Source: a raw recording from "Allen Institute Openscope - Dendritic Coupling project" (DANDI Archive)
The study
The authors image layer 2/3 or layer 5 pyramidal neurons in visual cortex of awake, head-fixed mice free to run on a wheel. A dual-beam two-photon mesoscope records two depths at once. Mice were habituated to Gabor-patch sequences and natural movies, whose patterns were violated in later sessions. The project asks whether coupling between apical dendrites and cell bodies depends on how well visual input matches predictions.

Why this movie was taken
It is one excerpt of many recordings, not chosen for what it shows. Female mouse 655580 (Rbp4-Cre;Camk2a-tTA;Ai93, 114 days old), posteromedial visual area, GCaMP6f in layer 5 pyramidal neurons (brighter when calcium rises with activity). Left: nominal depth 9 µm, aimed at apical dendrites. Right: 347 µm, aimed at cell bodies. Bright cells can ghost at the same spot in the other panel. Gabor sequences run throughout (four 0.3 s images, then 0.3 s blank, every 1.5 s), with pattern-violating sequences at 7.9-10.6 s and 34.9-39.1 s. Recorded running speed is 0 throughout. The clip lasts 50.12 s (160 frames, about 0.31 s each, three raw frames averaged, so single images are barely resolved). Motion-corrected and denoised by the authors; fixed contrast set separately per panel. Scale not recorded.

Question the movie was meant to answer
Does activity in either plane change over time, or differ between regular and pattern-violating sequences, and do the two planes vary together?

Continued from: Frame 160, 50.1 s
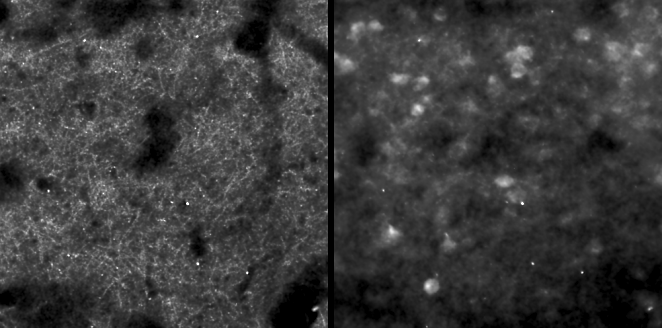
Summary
Layer 5 pyramidal neurons receive input on an apical tuft near the pia and on basal dendrites around the soma. Back-propagating spikes and dendritic calcium spikes can link the two zones. Here both populations sat near a quiet baseline, broken by brief events. Whole stretches of tuft branch lit together, as expected of regenerative dendritic spikes or back-propagating bursts, and the same branches were reused: one arbor fired at 3.2, 10.7, 21.4, 25.8-26.2 and 42.6 s, never with a visible somatic partner. One triangular soma flared more than ten times, sometimes with the tufts quiet (22.7 s), sometimes amid wide tuft activity (19.9, 26.8, 37.2 s). Broader episodes involved both planes at 19.5-19.9, 26.8, 28.7-29.6 and 43.8 s; that at 28.7-29.6 s passed through three largely different sets of dendrites, which suggests shared input. A central soma and one group of branches rose together at 30.9 and 32.5 s, and an edge soma with a forked dendrite at 38.1 s, both plausible soma-tuft pairs. By 50.1 s only the triangular soma remained active.

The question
Partly. Activity clearly changes over time in both planes: compare quiet frames (0.0, 17.3 s) with active ones (9.5, 29.0 s). The planes vary together as populations: after slow drift is removed, their background haze correlates at about 0.92 with no lag, against at most 0.25 when one is shifted in time. Shared input could cause this, but crosstalk and a common movement or illumination artefact cannot be fully excluded. Single events match inconsistently: soma and branches rose together at 32.5 s, but tufts lit alone at 9.5 and 21.4 s. No violation effect is evident. If only the fourth image changes, as in a related dataset (PMC10192216), the events at 8.2 and 37.2 s began before a changed image; the one at 9.1 s followed one, but larger events occurred during regular sequences. Background change after the five probable changed images lay within the spread for 28 regular ones. So few trials cannot exclude a small effect.

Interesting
1. Thin processes usually lost calcium before somata. Basal dendrites halved between 29.9 and 30.3 s while their soma stayed saturated, and candidate tufts faded first at 4.4, 33.1 and 39.4 s; an edge branch at 27.1 s did not. Slower somatic kinetics are known in V1 (PMC6974354); continued spiking is possible. Confidence is moderate. Test: evoke counted spikes by patch clamp while imaging both compartments faster and without saturation.

2. The recurring arbor fired five times with no soma, and the triangular soma without a consistent tuft. In V1 almost all tuft events reach the soma, while about 40% of somatic events fade before the tuft (PMC6974354). So the arbor's soma is probably out of view, and the soma's bursts may not always invade its tuft. Confidence is moderate for the first, low for the second. Test: label sparsely, trace each trunk, then image both over many trials.

3. Different dendrites and somata were recruited in succession at 28.7-29.6 s in a stationary mouse. This may reflect changing internal state or successive images. Succession is fairly certain, its cause is not. Test: align many repeats to image onset, record pupil size, and compare with a grey screen.

